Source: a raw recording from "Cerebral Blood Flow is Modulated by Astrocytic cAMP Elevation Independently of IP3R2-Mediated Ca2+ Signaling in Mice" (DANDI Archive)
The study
The authors ask whether raising cAMP in mouse cortical astrocytes changes vessel diameter, and whether that needs calcium release through IP3R2. Astrocytes express bPAC, a bacterial enzyme that makes cAMP under blue light, delivered by AAV; control mice, IP3R2 knockouts, startle and whisker stimulation are comparisons.

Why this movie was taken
It is one of many recordings, from the control group for the bPAC mice; what the controls express instead of bPAC is not stated. Male C57BL/6j, 11 weeks, ketamine-xylazine anaesthesia. Somatosensory cortex is viewed from above with a one-photon macroscope (560 nm excitation). A red astrocyte calcium indicator brightens as calcium rises; vessels are dark and single cells are not resolved. Left: fluorescence. Right: smoothed change from the first 14 s, mid-grey none, white brighter, black dimmer, -20% to +20%. The clip covers 0 to 89.4 s, 150 frames 0.6 s apart, each averaging 3 raw frames at 5 Hz, cut from a longer recording. A 25 ms blue pulse is expected at about 14 s, but its time is not stored or clearly visible here. No scale; orientation may be rotated or mirrored. Bleaching and motion are uncorrected; blood volume, movement and bleaching also alter brightness.

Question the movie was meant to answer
Without bPAC-driven cAMP, does the astrocyte calcium signal change around a brief blue-light pulse, and if so when and where?

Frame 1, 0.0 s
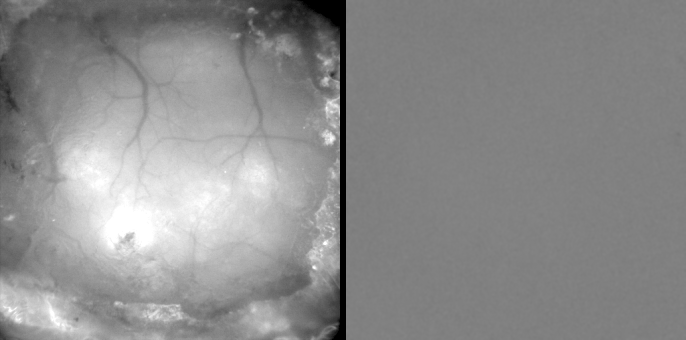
The cortical astrocytes filmed here tile the tissue with fine processes and wrap the vessels with endfeet. In other work, their calcium rises largely when Gq-coupled receptors, such as those for noradrenaline, generate IP3 and open IP3R2 channels on the endoplasmic reticulum. cAMP is a separate messenger, normally made by the cells' own adenylyl cyclases, and whether raising it mobilises that calcium store and changes vessel diameter is the study's question. This mouse lacks bPAC, so the coming blue pulse should not make cAMP through that enzyme. Any response would have to come from light, heat, arousal, spontaneous activity or blood volume, and anaesthesia usually suppresses astrocyte calcium events.

At the start the astrocyte population is at rest: the change map is almost evenly neutral, with no patch of cells departing from its own 14 s baseline. Branching surface vessels stand out because haemoglobin absorbs light and blood carries no indicator. Indicator fluorescence is strongest in a few patches, especially around a small dark blemish that may be an injection site. That pattern probably reflects uneven expression and illumination more than higher resting calcium, since raw brightness cannot separate the two.

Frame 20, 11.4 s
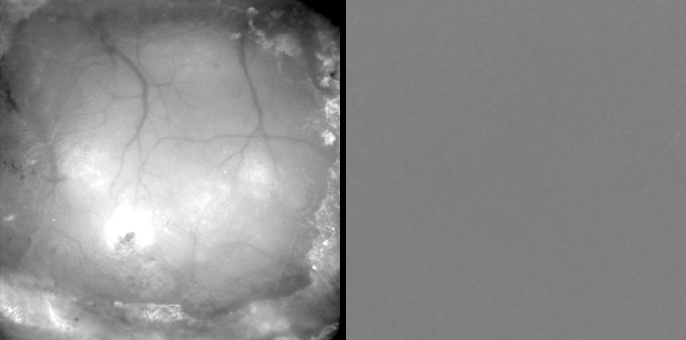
The astrocyte population stays quiet through these 11 s before the expected blue pulse. No patch of cortex brightens or dims beyond flicker on the change map, and nothing spreads across the field. This interval lies inside the 14 s used as baseline, so a constant calcium level would look neutral whatever its height, but a large transient or wave should still have stood out. Its absence fits anaesthesia, under which noradrenaline release, and so Gq-IP3 drive to IP3R2, is probably low. Small events in single processes or endfeet may continue unseen, because each point blends light from many cells and depths.

Two slow trends are already under way, each too small to see in a single frame. The central cortex loses about 0.4%, probably mostly to bleaching, and the two large surface vessels lighten by about 0.2% relative to the tissue beside them. The reference for judging the pulse is therefore quiet but gently sloping, and neither trend can have been started by the blue light.

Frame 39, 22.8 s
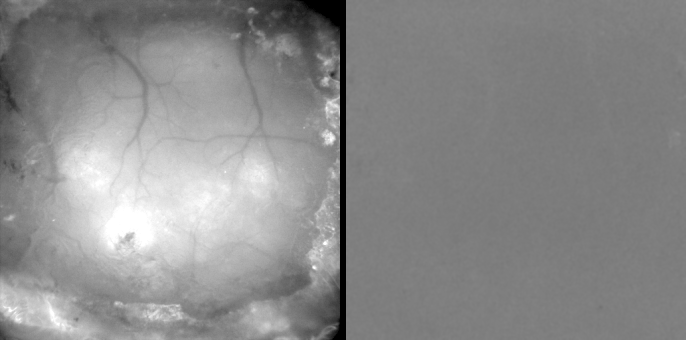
The astrocyte population shows no calcium rise in the roughly 9 s after the expected blue pulse. No patch of cortex brightens and no wave spreads. In a bPAC mouse of this study under the same anaesthesia, the signal starts climbing about 3 s after the expected pulse and reaches about 16% near 8 s, so a response of that kind would be unmistakable here. Light alone has not visibly mobilised the IP3R2 store in this mouse.

The signal instead drifts down, to about 0.7% below baseline in the central cortex. Roughly 0.5% of that is lost between about 13.8 and 15.6 s, close to the expected pulse. A light effect on the indicator or on blood volume could do this, but the centre was already dimming faster than the margins before the pulse, and whole-field wobbles are nearly as large at other times, so the dip cannot be tied to the light.

The two large surface vessels keep lightening slowly relative to the tissue and become just discernible by 21 to 22.8 s. The trend continues from the baseline, so it is not a response to the pulse. Unequal bleaching, slight narrowing or better-oxygenated blood could each contribute.

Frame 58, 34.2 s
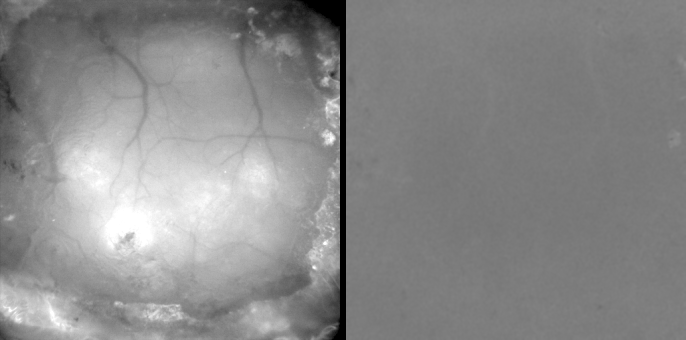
The astrocyte population still shows no calcium rise about 20 s after the expected pulse. The cortex keeps drifting slowly darker, to only about 1% below baseline in its centre, with no onset or moving front. A store release through IP3R2 would normally brighten the indicator within seconds, so this gradual fall fits bleaching better, though more absorbing blood or a small calcium decline could add to it.

The two large vessels hold their lighter traces through 24 to 29 s and strengthen slightly by 34.2 s, to about 0.35% above the flanking tissue. Their apparent coming and going by eye is noise, so this interval gives no evidence of a pulsing vessel tone. The vessels are lighter mainly relative to the darkening tissue, so part of the contrast may mean that light over the vessels, where indicator contributes less, bleaches less. Slow narrowing or rising blood oxygenation remains possible.

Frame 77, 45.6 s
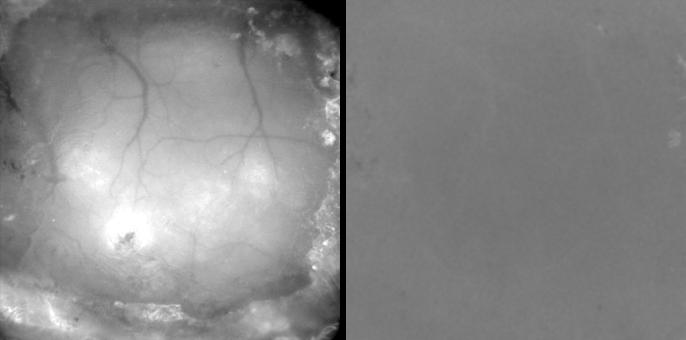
The astrocyte population remains without a detectable calcium rise some 31 s after the expected pulse: no patch of cortex brightens and no front crosses it. In other work, bPAC activity decays with a time constant of about 10 s after a light flash (PMC8522238), so most cAMP synthesis in bPAC-expressing cells would already be over by now, although cAMP effects can outlast it. In a bPAC mouse of this study the calcium rise has subsided by about 31 s on the clip clock. The control cells have therefore passed through the main response window quietly, though small process or endfoot events could still be averaged away.

The cortex dims a little further, to about 1.5% below baseline in its centre. This slow, onset-free course is compatible with bleaching, without excluding a small calcium or blood-volume contribution.

The lighter traces along the two large vessels persist and strengthen only slightly, with no new vascular event. The cortex itself stays in place to within a few hundredths of an image point, so sideways movement is not what produces the traces.

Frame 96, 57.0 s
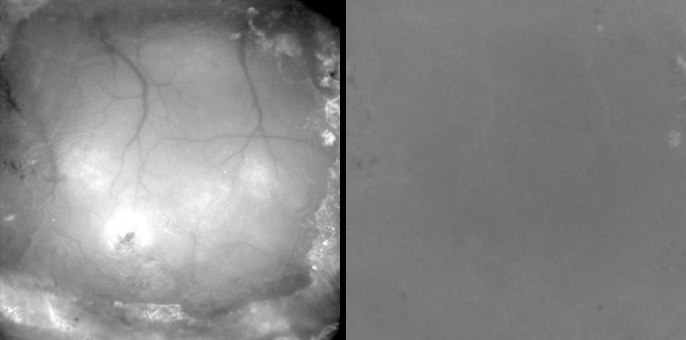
The astrocyte population still shows no detectable calcium rise about 43 s after the expected pulse. No patch brightens and nothing spreads, so the IP3R2 store shows no sign of a delayed, large-scale release in this mouse.

The cortex dims faster than before, to about 2.1% below baseline in its centre and 2.5% at most, near the second vessel's branches. Across the window, brighter tissue tends to lose a larger fraction of its light, including the tissue beside the blemish, which fits bleaching of indicator over a steadier background. Bleaching under constant light should slow rather than speed up, however, so the faster loss suggests that blood absorption, excitation strength or a small calcium decline also contributes.

The lighter traces strengthen steadily, and the branch point of one vessel becomes discernible from about 53 s. Dilation of these vessels would normally darken them, so it is an unlikely cause of the dimming, although more blood in unresolved capillaries could contribute. Unequal bleaching fits traces that grow as the tissue darkens. Slight narrowing or better-oxygenated blood also fits.

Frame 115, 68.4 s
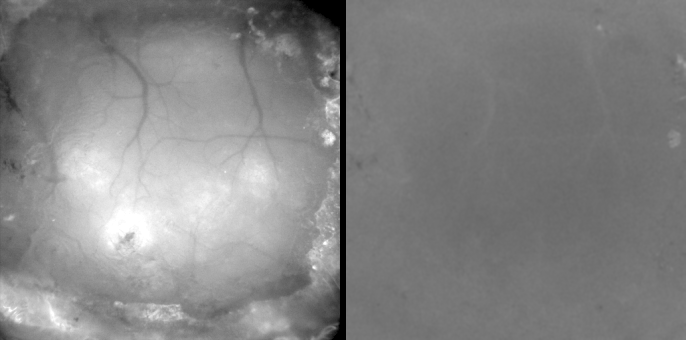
The astrocyte population still shows no detectable calcium rise some 54 s after the expected pulse. The cortex continues its quicker decline, from about 2.1% to 2.8% below baseline in its centre, without an abrupt onset or a moving front. Bleaching may supply most of this, but its undiminished pace leaves room for changes in blood volume, excitation or resting calcium.

The surface vessels give the clearest local signal so far. Their lighter traces hold steady through 58.8 to 60.6 s, step up slightly by about 62 to 64 s, and at 68.4 s stand about 0.6% above the flanking tissue, outlining the branch point and, faintly, its side branches. Because they grow without a clear rise and fall, they give no evidence of vasomotion. Gradual narrowing or better-oxygenated blood, unequal bleaching, or both could build them. Endfoot calcium remains possible but cannot be separated from absorption by blood. No abrupt change in vessel width is visible, and nothing ties the trend to the pulse.

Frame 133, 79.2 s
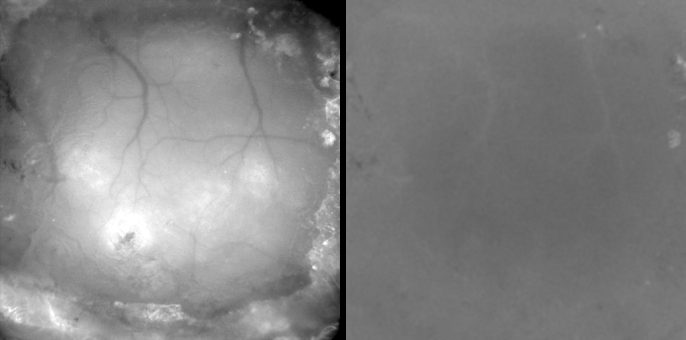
The astrocyte population still shows no detectable calcium rise about 65 s after the expected pulse. No patch brightens and nothing spreads. The cortex dims further, from about 2.8% to 3.3% below baseline in its centre, and nearly 4% in the darkest tissue beside the blemish and below the second vessel's branch point. The loss has not clearly slowed over most of this interval, so it still does not look like bleaching alone.

The two large vessels keep their lighter traces throughout. The side branch linking toward the second vessel's branch point also persists at about 0.25 to 0.3% above its surroundings, at the limit of what a single frame shows, so its apparent loss by 75.6 to 79.2 s is not a vascular event. Slow narrowing or rising oxygenation remains possible for the whole set. A small light spot appears abruptly at the window margin beside the second vessel at 78.6 to 79.2 s, but the cortex does not shift with it, so it looks like a local change at the margin rather than movement of the brain.

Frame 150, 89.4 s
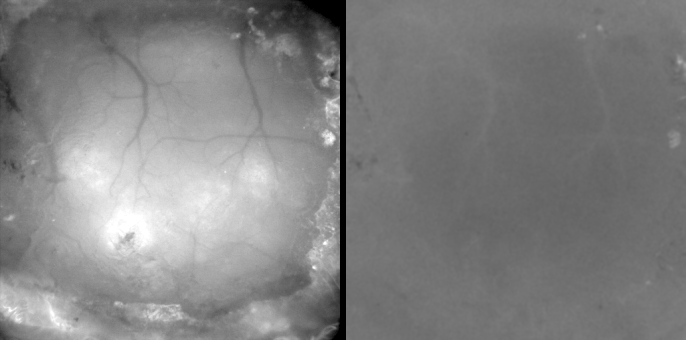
The astrocyte population ends the clip without a detectable calcium rise, about 75 s after the expected pulse. No patch brightens and no front crosses the cortex, which levels off at about 3.4% below baseline in its centre and 4% in its darkest tissue. In this control, then, the light alone produces no visible large-scale calcium release. Small endfoot or process events could still be averaged away, and one anaesthetised recording cannot show whether cAMP would act through IP3R2.

The two large vessels and their branches keep their lighter traces, now about 0.7% above the flanking tissue on the trunks. Over the clip the trunks' dark profiles have become about a tenth shallower and their fitted width about 3% narrower, too little to see by eye. A slow loss of absorbing blood, by slight narrowing or better oxygenation, would do this. Unequal bleaching probably adds to it, but a second recording of this mouse dimmed just as much with a much smaller vessel change, so bleaching alone is less likely. The brain shows no lasting shift, and defocus should broaden the profiles rather than narrow them.

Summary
Cortical astrocytes tile the tissue and wrap vessels with endfeet. In other work, IP3 opens IP3R2 channels and releases calcium from their endoplasmic reticulum, while cAMP is a separate messenger whose access to that store the study tests. This control mouse lacks bPAC, so blue light should not make cAMP through it.

The astrocyte population stayed quiet from 0 to 89.4 s: no patch brightened and no wave spread, before or after the pulse expected at about 14 s. The central cortex dimmed instead, by about 0.7% at 22.8 s, 1% at 34.2 s, 2.1% at 57 s, 2.8% at 68.4 s and 3.4% at the end. Bleaching probably contributes most, but the loss was fastest from about 45 to 75 s and bleaching should slow with time, so blood, excitation strength or a small calcium decline probably adds to it.

The two large surface vessels lightened steadily relative to the tissue, beginning before the pulse, and outlined a branch point and side branches by 68.4 s. Their fitted width fell by about 3% over the clip, too little to see by eye.

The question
Largely answered for this recording. I found no astrocyte calcium rise, local or widespread, around or after the expected pulse. A brief rise of about 0.5% lasting several seconds in a patch a tenth of the window wide would have been detected. Three other anaesthetised control recordings likewise only drift down, by about 3 to 4%. A bPAC mouse under the same anaesthesia brightens by about 16% and peaks about 8 s after the expected pulse, so anaesthesia alone does not hide such a response. This same mouse, recorded awake a week earlier, showed swings of more than 10%, including one before the light, so its signal can change strongly in that state.

The answer is limited because the pulse time cannot be confirmed in this clip, process or endfoot events would be averaged away, and a dip of about 0.5% near 14 to 15.6 s cannot be separated from drift and flicker. These are single recordings, so they illustrate the contrast with bPAC rather than test it, and they do not show what the cAMP response needs.

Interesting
1. The large vessels lightened by about 0.8% relative to tissue from start to end, while their dark profiles became about a tenth shallower and 3% narrower. A second recording of this mouse dimmed as much but its vessels changed far less, so unequal bleaching is unlikely to be the whole cause. Slight narrowing or better-oxygenated blood is possible. I am confident of the trend, but not of its cause. It is opposite to the arteriole dilation that stronger blue light causes in mice without opsins (PMC5290324). Reflectance imaging or two-photon diameter measurements would test it.

2. The central cortex lost about 0.5% at about 13.8 to 15.6 s, close to the expected pulse. It could be an effect of light on the indicator or on blood volume, but the central dimming began earlier, and other controls show similar wobbles at unrelated times, so confidence is low. Averaging many trials with a recorded pulse time, and sham trials without light, would settle it.

3. Brighter tissue tended to lose a larger fraction of its light, including beside the blemish, and the loss sped up mid-clip. The first fits bleaching of indicator over a steadier background, while the second does not. I am fairly confident of both patterns. Recordings at several excitation powers would test bleaching, and a calcium-insensitive red fluorophore with a haemodynamic correction would separate blood from calcium.

